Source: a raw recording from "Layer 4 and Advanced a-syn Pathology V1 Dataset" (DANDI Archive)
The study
Alpha-synuclein preformed fibrils, which seed Lewy-like aggregates, were injected into mouse primary visual cortex (V1), and neuronal calcium was imaged there in vivo months later. Layer 4 was followed at 3-6 months in Scnn1a-Cre:GCaMP8s mice; other mice were imaged at a more advanced stage.

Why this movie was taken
It is one of many runs collected to follow V1 activity. This is a spontaneous activity run in live mouse 1155, 4 months after injection; the file does not say whether it received fibrils or was a control. Two-photon imaging of GCaMP8s, mainly in layer 4 excitatory neurons, which brightens when they fire; aggregates are not labelled. Left: fluorescence, fixed contrast. Right: rise above baseline (dF/F against each pixel's 30th percentile in the clip), black 0% to white +113%; fine speckle is noise and embossed edges are tissue motion. The clip is a 59.6 s excerpt (raw frames 1959-2558 of 3000, 10 Hz), four raw frames averaged per movie frame (0.4 s each), so faster events are blurred. Frames were rigidly aligned and smoothed; bleaching was not corrected. Spatial scale not recorded; the picture may be rotated or mirrored. The clip was not chosen for its content.

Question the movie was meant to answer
What spontaneous calcium activity, if any, occurs in this field, where, when, and is any of it shared between cells?

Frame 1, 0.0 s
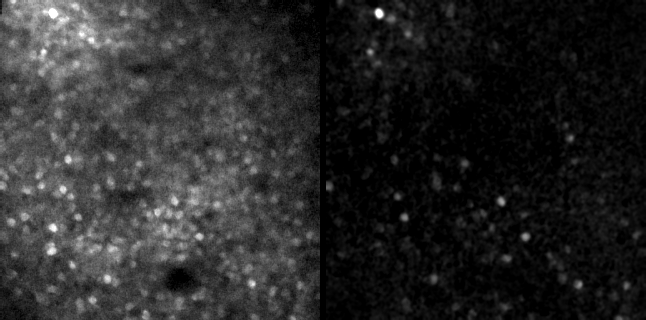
The field is mouse V1, where mainly layer 4 excitatory neurons carry GCaMP8s: small, densely packed cell bodies set in a haze of labelled dendrites and axons. The dark round gap among them is probably a blood vessel, which excludes the sensor. In healthy cortex these cells receive thalamic drive and pass it on, largely to layer 2/3; without a set stimulus, recurrent input, eye input and arousal can still make them fire. Spikes open voltage-gated calcium channels, and GCaMP8s brightens as calcium binds, so each transient reports recent firing. The run asks which cells fire spontaneously, and whether together. Fibril-seeded aggregates could alter that excitability, but this animal's treatment is unknown and no aggregates are labelled.

At this moment activity is sparse. A dozen or more scattered somata sit above baseline while most of their neighbours stay near it, and the strongest lies in the region of brightest neuropil, where the surrounding haze is also faintly raised. Many cells bright in raw fluorescence show little dF/F, so their brightness probably reflects expression, resting calcium or sustained firing more than a new transient. The active cells are spread out with quiet cells between them, which suggests individual firing over a field-wide event, but one 0.4 s average cannot show whether they rose together.

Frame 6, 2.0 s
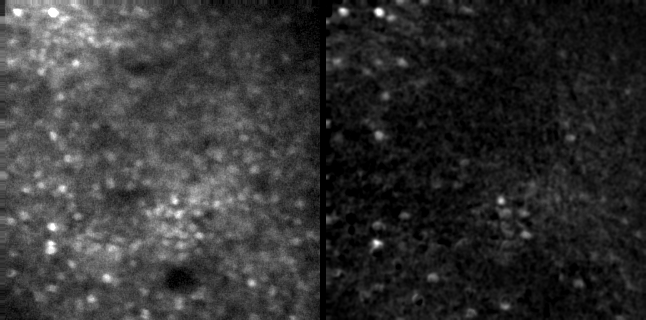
The active set of neurons turns over while the tissue moves. In and beside the brightest neuropil, two somata brighten by 0.8 s. A corner cell and a cell touching an already bright soma further down the same side follow at about 1.2 s, and one lying between these groups rises by 1.6-2.0 s. This staggering looks more like separate bursts, or loosely linked recruitment, than one synchronous event.

The strongest cell stays high throughout, probably through repeated spiking, since GCaMP8s should decay noticeably within 2 s of a single brief burst. A cell above the vessel gap peaks at about 0.8-1.6 s and then falls, and several initially active cells dim, as expected when firing slows and calcium is cleared.

The image border shifts during this interval and cell edges look embossed by 2.0 s, so the mouse may have moved. A small depth change could swap some cells in and out of focus; likewise, the faint rise in haze on the opposite side is not secure evidence of shared input.

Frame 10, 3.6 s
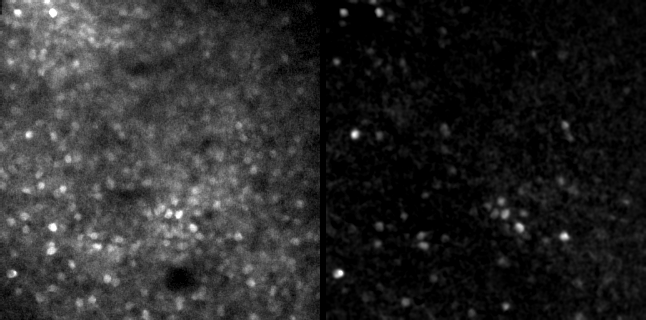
A new group of neurons fires within about a second, more closely timed than the earlier turnover. From 2.8 to 3.2 s, a soma on the side below the bright neuropil, one in the corner beyond it and one across the field past the vessel gap rise steeply. Somata in the dense cluster above the gap join one after another, the last strengthening through 3.6 s. An adjacent pair farther up peaks at about 2.8-3.2 s, then fades.

Neighbouring cells hold their places, so these rises are probably real bursts rather than focus changes. About 18 cells start to rise within 0.8 s, more than separately timed bursts would usually give, so chance alone is an unlikely explanation. Quiet cells lie between them, which suggests that a weak common input, perhaps thalamic, recurrent or arousal-linked, tips only some cells past threshold. Haze is lifted by about a tenth at 2.8 s and is back to its usual level by 3.6 s, as shared input could produce.

The two long-active cells in the brightest neuropil, the strongest one and the corner cell, both dim by 3.6 s, presumably as their firing slows.

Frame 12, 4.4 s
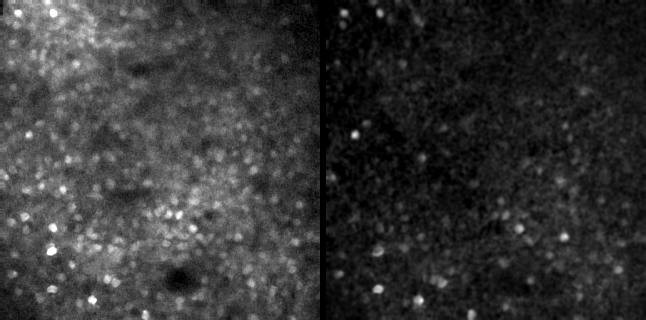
Firing passes to a different, partly local set of neurons while the earlier group quiets. Between the far corner and the vessel gap, an adjacent pair beside the gap and a soma at the field edge have risen by 4.0 s. Three more somata nearby, weaker then, become bright at 4.4 s. Their overlapping onsets fit a shared input to neighbouring cells, though separate bursts could produce the same sequence, and the timing does not show a wave spreading from the cluster.

The corner soma from the last burst falls to less than half of its 3.6 s level by 4.4 s, and several cells in the cluster fade too, as expected when firing slows and calcium is cleared. The cell beyond the gap and the one below the bright neuropil decline less, so they probably kept spiking.

Haze rises unevenly: by up to a fifth toward the side opposite the bright neuropil and around the vessel gap, but hardly at all in the bright neuropil itself. Cell outlines stay sharp, so regional synaptic drive is a better explanation than a uniform loss of focus, although slight embossing near the cluster leaves some part for motion.

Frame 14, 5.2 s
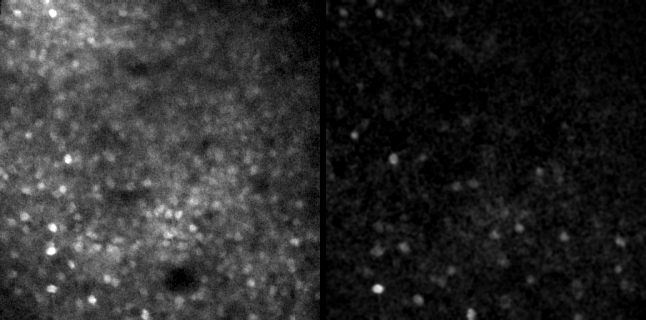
The shared burst subsides, and by 5.2 s only a few neurons stay strongly active. The adjacent pair beside the vessel gap and two of the three somata that had just joined them fade, as do the cell beyond the gap and the one below the bright neuropil, probably as firing slows and calcium is cleared. The third of those recruits, toward the far corner, remains the strongest in the field, and the soma at the field edge holds up too, so both probably kept spiking.

A soma close to the fading cell below the bright neuropil, near baseline at 4.8 s, rises steeply by 5.2 s, suggesting a fresh individual burst. Weaker rises appear in a few scattered cells, including two neighbours above the cluster.

Haze is lower by 5.2 s, consistent with fading network input. Embossing at 4.8 s means a focus change may contribute to the broad dimming, but it would not easily explain the abrupt new burst.

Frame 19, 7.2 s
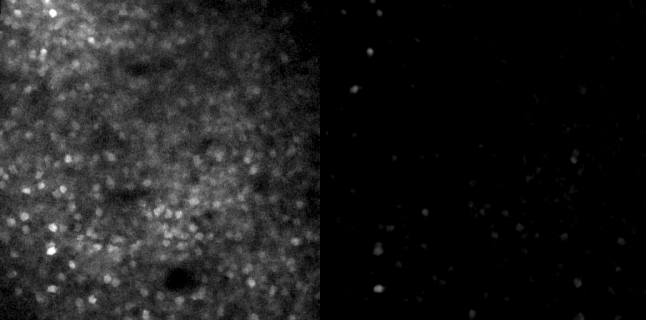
The shared background drive withdraws, while a few neurons add separate bursts. The soma that rose steeply at 5.2 s peaks by 5.6 s and decays to near baseline by 7.2 s, which fits a short spike burst followed by calcium clearance. The strongest cell, toward the far corner, stays high to about 6.0-6.4 s and then dims, so its sustained firing is probably easing. The soma at the field edge fades too.

Against this decline, a soma at the lower margin of the bright neuropil rises by 6.0 s. At 6.4 s one beside the dense cluster and one below the bright neuropil rise together, far apart; a faint process runs from the second toward the field edge, probably a dendrite.

By 7.2 s haze has fallen about 13% below its usual level almost evenly across the field. Resting cells keep their contrast and their pattern, so a focus shift is unlikely and withdrawn synaptic drive in the neuropil is the better reading. Because haze also adds to every soma's signal, its loss makes the population look more silent than it is: measured against their surroundings, the recently active cells still keep about two-thirds of their rise.

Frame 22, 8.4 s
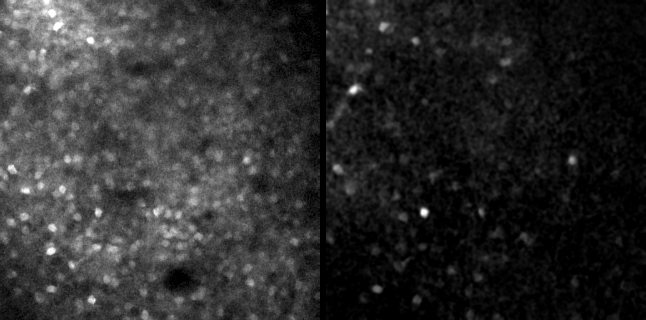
After a pause of about a second with no new bursts, a group of neurons rises together at 7.6-8.4 s as the haze recovers. The soma below the bright neuropil, already active at 6.4 s, brightens sharply, and the process running from it toward the field edge brightens with it. This is probably its dendrite, filling with calcium as spikes propagate back into it. The soma beside the dense cluster also jumps at 8.0 s and strengthens by 8.4 s, probably a new burst. A soma at the same-side edge, one inside the bright neuropil and one across the field join by 8.4 s. About 15 onsets fall within 0.8 s, more than separately timed bursts would usually give, so drive returning after the pause, perhaps with arousal, is likely.

Haze climbs from 13% below its usual level to about 10% above it in the bright neuropil, but only just back to usual around the vessel gap. Resting cells keep their pattern, so refocusing is an unlikely cause of the whole change, though the border shift shows some movement.

The formerly strongest cell, toward the far corner, does not return to baseline: it holds a moderate level, so it probably kept firing at a lower rate.

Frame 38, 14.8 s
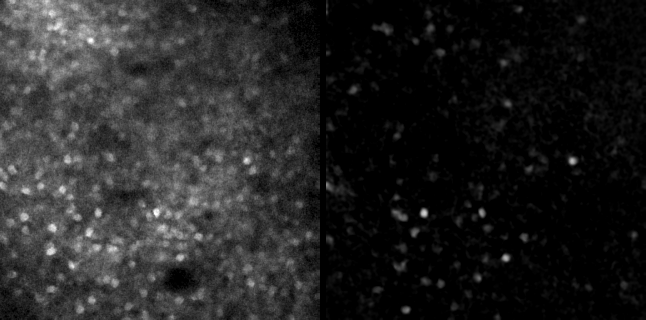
A few neurons now fire persistently while others add shorter, staggered bursts, so activity is carried by individual cells more than by a population event. The soma beside the dense cluster and the one across the field stay bright through 14.8 s, dimming only late. A third, at the cluster's upper edge, is strong by 9.6 s, peaks near 10.4 s and then partly falls. GCaMP8s should clear within a second or two of one burst, so all three probably kept spiking. Their overlap fits weak shared drive, but their different time courses argue against tight coupling.

The soma below the bright neuropil fades steadily, and its process fades with it after the motion-prone moment, which strengthens the dendrite reading. A soma between it and the cluster peaks at about 11.6-12.8 s, and one at the nearby field edge at 12.8-13.6 s. Cells beside the persistent soma rise modestly by 12.8 s, and one above the vessel gap strengthens through 14.8 s.

Haze drops by 9.6 s while these somata stay bright, so their signals are not simply neuropil spillover.

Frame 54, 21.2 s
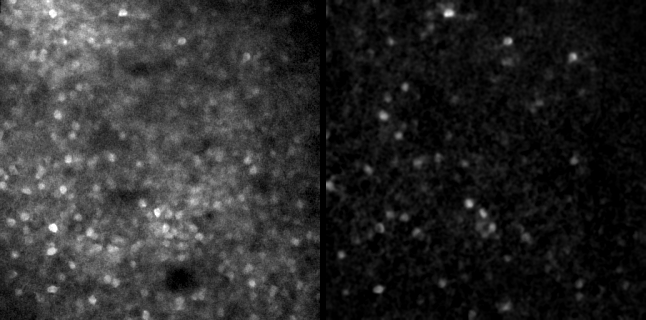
Activity passes from the long-firing neurons to a new, scattered set, with few cells active in between, near 18-19 s. The soma beside the dense cluster keeps weakening from 16.0 s, while the one across the field and the one above the vessel gap hold until 18.0 s and are much fainter by 19.2-19.6 s. Such unequal endings suggest each cell's firing stops on its own. A soma near the corner beyond the bright neuropil's side fires in two steps, at 17.2 and more strongly at 18.4 s, then fades within about two seconds, probably two separate bursts.

One lasting replacement, next to the soma at the cluster's upper edge, appears by 16.0 s, strengthens to about 20.0 s and remains bright, so it probably kept spiking. A soma between bright neuropil and cluster climbs from 18.0 s to a peak near 20.0 s within a local halo, perhaps its own dendrites or nearby out-of-focus cells. As it fades, a close neighbour brightens by 21.2 s. A nearer-edge soma also peaks at 20.0 s, so recruitment overlaps without being synchronous.

By 21.2 s, cells at and beyond the bright neuropil's margin flare as haze rises slightly, which fits weak shared drive, though a slight border shift leaves motion possible.

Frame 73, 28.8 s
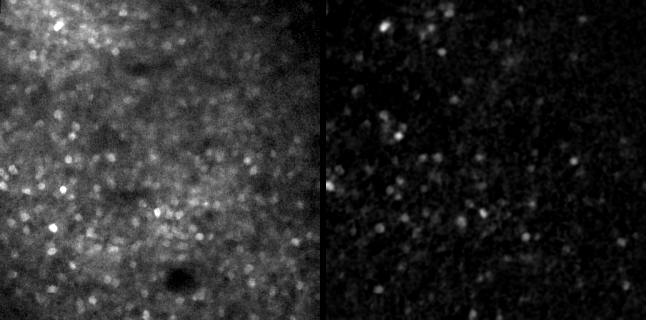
Several neurons fire over about two seconds while haze is raised, then activity passes to fewer, mostly persistent cells. By 22.0 s two separated somata on the side below the bright neuropil jump together. One then fades over about three seconds, as after a burst followed by slowing spikes; the other dims by 25.2 s but rises again at 26.0 s, probably with renewed spiking. By 23.6 s a soma nearer the bright neuropil and one at the same-side field edge brighten, and both remain active at 28.8 s. A far-side soma follows, peaking at 24.0 s, then fades. About 20 cells are bright near 23 s, but their onsets are spread widely enough that chance overlap of separate bursts could explain the timing.

The three cells at and beyond the neuropil margin hold to 23.6 s and drop together by 24.8 s as haze falls. That matches loss of common input, though refocusing could contribute.

At 25.2 s a soma inside the bright neuropil jumps and stays strong to the end of the interval, while one at the edge beyond the vessel gap flares at 26.0 s and fades over about two seconds. Another, below the bright neuropil, flashes at 26.0 s and is mostly gone by 26.8 s. All stay compact, so spiking is the likeliest cause.

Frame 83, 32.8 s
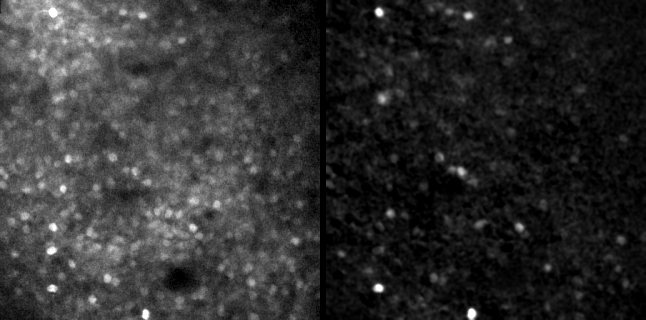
Firing passes again to a new, partly overlapping set of neurons. Around 30.0 s a far-side soma and one beyond the bright neuropil's margin brighten together, then decline, probably after short bursts with weak shared drive or a chance overlap. The soma at the edge beyond the vessel gap, which had flared only briefly before, is very bright from 30.4-30.8 s through 32.8 s. So is one inside the bright neuropil beside the earlier persistent cell: it is the soma that was strongest at the start of the clip, firing hard again. Both neighbours are resolved at 30.0 s, so this is a handover between neighbours and not one cell shifting. These sustained signals suggest repeated spiking.

By 30.8 s the earlier persistent somata at the same-side edge and nearer the bright neuropil have faded, while a softer-edged neighbour holds to 32.8 s. The soma toward the far corner that led the field at 5-6 s, moderately active from 30.0 s, fires strongly from 32.0 s.

At 32.8 s a short row of adjacent somata between bright neuropil and cluster brightens, perhaps sharing local input. Streaky tissue motion makes this grouping less secure.

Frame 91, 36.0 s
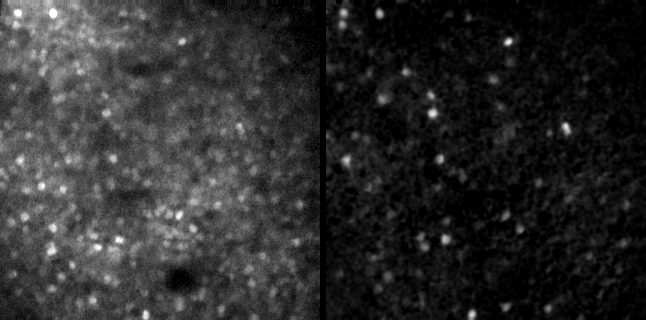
The neurons hand activity over to a new, scattered set in a closely timed burst. The row between bright neuropil and cluster stays resolved at 33.2 s as the streaks ease, so its joint rise was probably real firing. Its members fade by 34.8 s, though unequally, and one recovers most of its brightness by 36.0 s while its neighbour keeps falling. The soma toward the far corner drops sharply after 34.0 s, while the one at the edge beyond the gap declines later and more slowly, so each cell's firing probably ends on its own.

A soma in the dense cluster peaks near 34.8 s, then weakens. Between 34.8 and 35.6 s, an adjacent pair below the bright neuropil, a far-side soma and one beside the cluster brighten together, and a faint soma beyond the bright neuropil flares. Around 14-15 onsets per 0.8 s, slightly more than chance overlap would usually give, point to shared drive, and haze is raised by about 3-5%, so that input was probably weak and selective. The resting cells' pattern also shifts slightly at 35.6 s, so a small focus change may exaggerate some rises; those that persist to 36.0 s as compact somata favour spiking.

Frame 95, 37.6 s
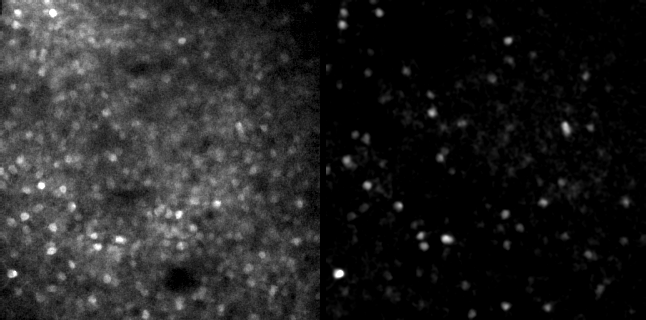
Staggered recruitment follows the closely timed burst, with new neurons firing before the previous set has fully cleared its calcium. On the side below the bright neuropil, one soma jumps at 36.4 s as the corner cell that fired in the burst near 3 s begins to rise. By 37.2 s this corner cell is the strongest in the field and stays there, so it probably fired a dense spike train. The soma beside the cluster strengthens, as does a nearby pair, and a soma between these groups joins by 37.2 s. Weaker far-side cells rise too. This spread over about a second fits a weak shared input that different cells reach threshold on at different times, but their order shows no travelling front.

The soma at the edge beyond the vessel gap fades, and the pair below the bright neuropil weakens, as their firing probably slows.

At 37.6 s haze drops abruptly across the field, from about 6% above its usual level to 5% below, while the active somata persist. Resting cells keep most of their contrast and stay in register, so withdrawn synaptic drive explains this better than refocusing. The somata dim partly because the haze beneath them is gone, which is not evidence of silence.

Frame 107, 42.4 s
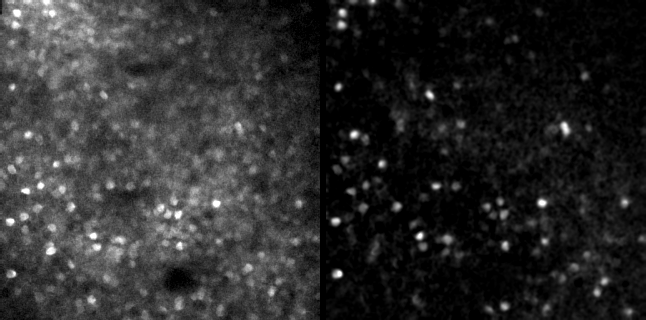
The population pauses briefly and then rebuilds its activity over about three seconds. At 38.4 s haze is about 18% below its usual level almost evenly across the field, and hardly any new bursts start from 37.6 to 38.4 s. Resting cells lose only about 7% of their contrast and keep their pattern, so withdrawn network drive is a better explanation than refocusing or a signal loss alone. V1 neuropil is known to fluctuate coherently over at least 200 micrometres (PMC5519560, layer 2/3). Against their surroundings, active cells keep about half of their rise, so firing slackens without stopping everywhere; the corner cell stays high, probably through repeated spiking.

About 14 cells then start to rise at 38.8-39.6 s, more than chance overlap would usually give. A soma on the side below the bright neuropil rises at 39.2 s and strengthens to 40.8 s. A second, closer to the cluster, jumps at 39.6 s, while farther up one soma takes over from an adjacent neighbour. A member of the pair near the cluster surges at 40.8 s. A far-side cell, cluster somata, edge cells and several beyond the vessel gap join by 41.2-42.4 s, a second group of onsets, while the soma beside the cluster wanes. Resting cells look softer at 40.0-40.4 s, and some stay dimmer as others sharpen, so a slight depth change may inflate this later recruitment.

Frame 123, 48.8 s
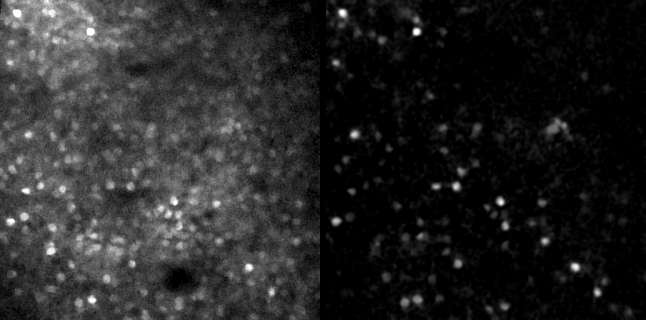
Activity is at its highest so far, with about 35 cells bright together until 45.6 s, and the dense cluster becomes the busiest spot. Its neurons mostly take turns instead of firing as a block. One member leads at 43.2 s, two neighbours overtake it by 44.4-45.6 s as it dims, and a soma just below strengthens by 46.8 s. By 48.8 s the two have nearly faded, while another member that stayed active throughout is the brightest. Local recurrent excitation or shared thalamic input could produce this, with each cell's firing ending separately. Compact neighbours changing in opposite directions are hard to explain by focus alone.

Between bright neuropil and cluster, a soma already bright is joined by its neighbour by 44.8 s; the newcomer then stays strong while the first declines, again suggesting loose coupling. The corner cell fades from 43.6 s and the soma beside the cluster wanes steadily, probably as long spike trains end.

Haze dips near 44.0 s, recovers by 45.2 s and stays within a few percent of its usual level, so no lasting loss of drive shows. Distant cells still start bursts: one on the other side of the vessel gap brightens from 45.2 to 48.0 s, and one in the bright neuropil climbs from 46.0 s to become very strong by 48.8 s. These look independent.

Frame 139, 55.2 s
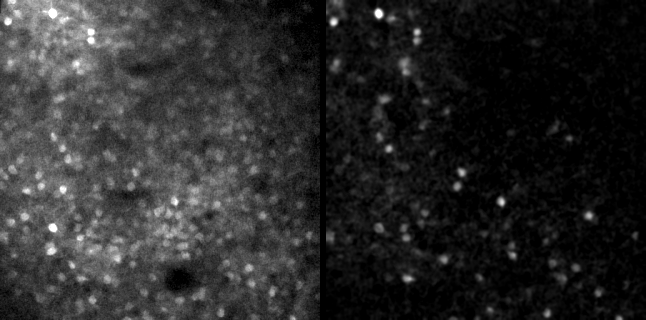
A set of neurons sustains its firing while the dense cluster grows quieter; the number of active cells stays near 20-25, well below the peak at 42-45 s. Between bright neuropil and cluster, a third soma strengthens beside the earlier two by 50.0 s. All three are bright together, then one fades by 52.0 s while the other two stay up, weakening only slowly. Local shared input could start such a group, but each cell's firing seems to end separately. The soma at the cluster's upper edge also stays bright, probably through repeated spiking.

On the side below the bright neuropil, two nearby somata become active by 50.0 s and persist, as a neighbour fades. Inside the neuropil, the soma that was strongest at the clip's start fires again from 50.0 s and is strongest once more by 51.2 s, and another begins to join its long-active neighbour at 53.2 s; both members of that pair remain resolved, so this is recruitment, not a shift in position. On the other side of the vessel gap, the earlier recruit wanes, while a separate soma jumps at 54.0 s, apparently independently. Haze lifts only slightly near the neuropil, giving little sign of a field-wide drive.

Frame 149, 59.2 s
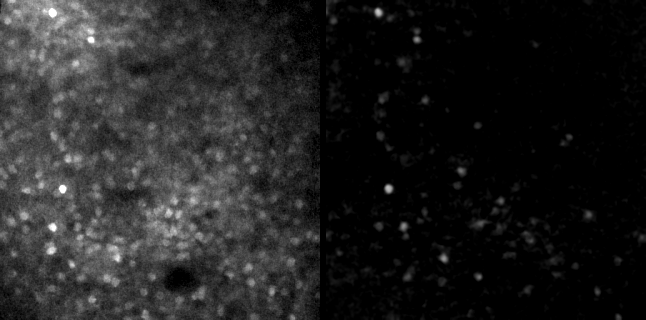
A few neurons keep firing or start again while others fall silent separately, so the clip ends with sparse, loosely coordinated activity. On the side below the bright neuropil, a soma near baseline at 55.2 s is very bright by 56.0 s, dims to 57.2 s, then brightens again at 58.0-58.4 s. This is best explained by two spike bursts with partial calcium clearance between them. Two somata near the vessel gap strengthen together by 56.4 s, perhaps through shared input. Of the adjacent pair between bright neuropil and cluster, only one surges at 57.2 s, so being neighbours does not enforce co-firing. The long-active pair in the neuropil also diverges, one member fading while the other stays high.

The soma at the cluster's upper edge wanes by 58.0 s, probably as its firing slows. At 59.2 s haze and nearly all somata drop together and embossing appears around the cluster. Motion or refocusing probably contributes, so this is not firm evidence of population silence.

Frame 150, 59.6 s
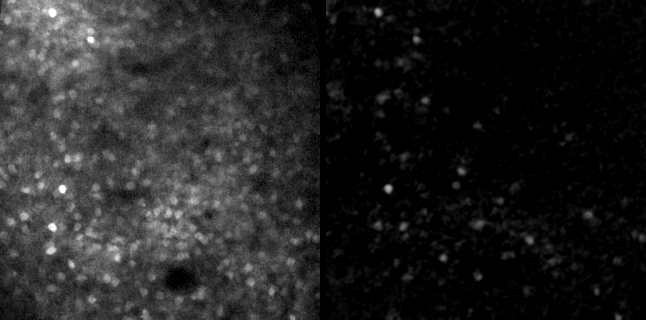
The neurons start no clear new burst in this last 0.4 s. The soma on the side below the bright neuropil remains among the strongest and dims only slightly, as do the two in the bright neuropil and several weaker cells nearer the cluster. Slow calcium clearance after firing eases could produce this, but the changes are small enough to be flicker. Haze recovers only slightly, to about 5% below its usual level. Resting cells are dimmer by a similar amount, so a lingering focus or signal change fits as well as weak synaptic drive.

Over the minute, these V1 neurons were spontaneously active mainly as scattered cells with staggered bursts and separate endings. Onsets grouped more tightly than chance near 3, 8, 35-36, 39 and 41 s, which suggests weak shared input; the groups at 8 and 39 s followed brief field-wide falls of haze, as if common drive was withdrawn and returned. The group near 22 s could be chance overlap. No travelling wave or synchronous firing of the whole field appeared. Without the animal's treatment or labelled aggregates, none of this can be attributed to alpha-synuclein.

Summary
Layer 4 excitatory neurons in V1 receive thalamic and recurrent input. When they spike, calcium enters and GCaMP8s brightens, then fades as calcium is cleared. Here the neurons kept firing spontaneously as scattered somata among quiet neighbours (0.0 s), while the active set turned over for the whole minute. Some cells stayed bright for seconds, probably through repeated spiking, such as the soma beside the dense cluster at 8-15 s. Others flared briefly, as at 5.2 s. Twice the haze fell across the whole field, by about 13% at 7.2-7.6 s and 18% at 38.4 s, with almost no new bursts, and a group of cells then rose together as it recovered. Activity was densest at 41.6-45.6 s, with about 35 cells bright; the dense cluster's members took turns (43.2-48.8 s), and activity was sparse by 59.6 s. During the two falls resting cells kept their pattern, so withdrawn drive is likelier than refocusing. A slow depth drift from about 35 s, partly reversed after 50 s, and the fall at 59.2 s are less secure.

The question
Partly answered. Spontaneous activity is clear: compact somata brighten and fade throughout, more often toward the bright neuropil, along the side below it and around the dense cluster than across the opposite side, where labelling is also dimmer. Some of it is shared, weakly. Onsets grouped beyond what time-shuffled cells give at 2.4-3.2, 7.6-8.4, 34.8-36.4, 38.8-39.6 and 40.8-41.6 s (14-18 cells per 0.8 s, against at most about 13 by chance); the group at 22 s did not. Rises were correlated between cells at only about 0.04 on average, no more for neighbours than for distant cells, and most of this vanished once haze and overall contrast were accounted for. That favours a diffuse common drive, or residual motion, over local clusters that fire together. The groups after 35 s coincide with the depth drift, so their size is less certain. No whole-field synchronous firing or travelling wave is established. Two of three other spontaneous recordings from this dataset also show onset groups beyond chance, so they are not peculiar to this run.

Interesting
1. Adjacent neurons alternate: cluster members swap at 43.2-48.8 s, and a neuropil pair hands over near 30 s. This could reflect local inhibition, different inputs or chance. I am fairly confident of the alternation, but not its cause. Test neighbour pairs against time-shuffled data over the full run, then silence interneurons.

2. Some somata remain bright in raw fluorescence with little dF/F, including one on the side below the bright neuropil at 0.0, 28.8 and 59.6 s; it rises modestly at 5.2 s and never exceeds about 40%. Sustained firing, high resting calcium or strong expression could explain this, and the percentile baseline would hide steady firing. Confidence in the cause is low. Targeted electrical recording, or a calcium-insensitive co-label, could separate these.

3. Haze falls without loss of focus at 7.2 and 38.4 s, then recovers with new bursts, perhaps reporting a brief withdrawal of shared synaptic input, as a change in arousal could cause. V1 neuropil is known to fluctuate coherently over at least 200 micrometres (PMC5519560, layer 2/3). Confidence is moderate that the haze change is neural and low about its source. Record pupil and running with a calcium-insensitive reference channel, and look for the same sequence across the full run.

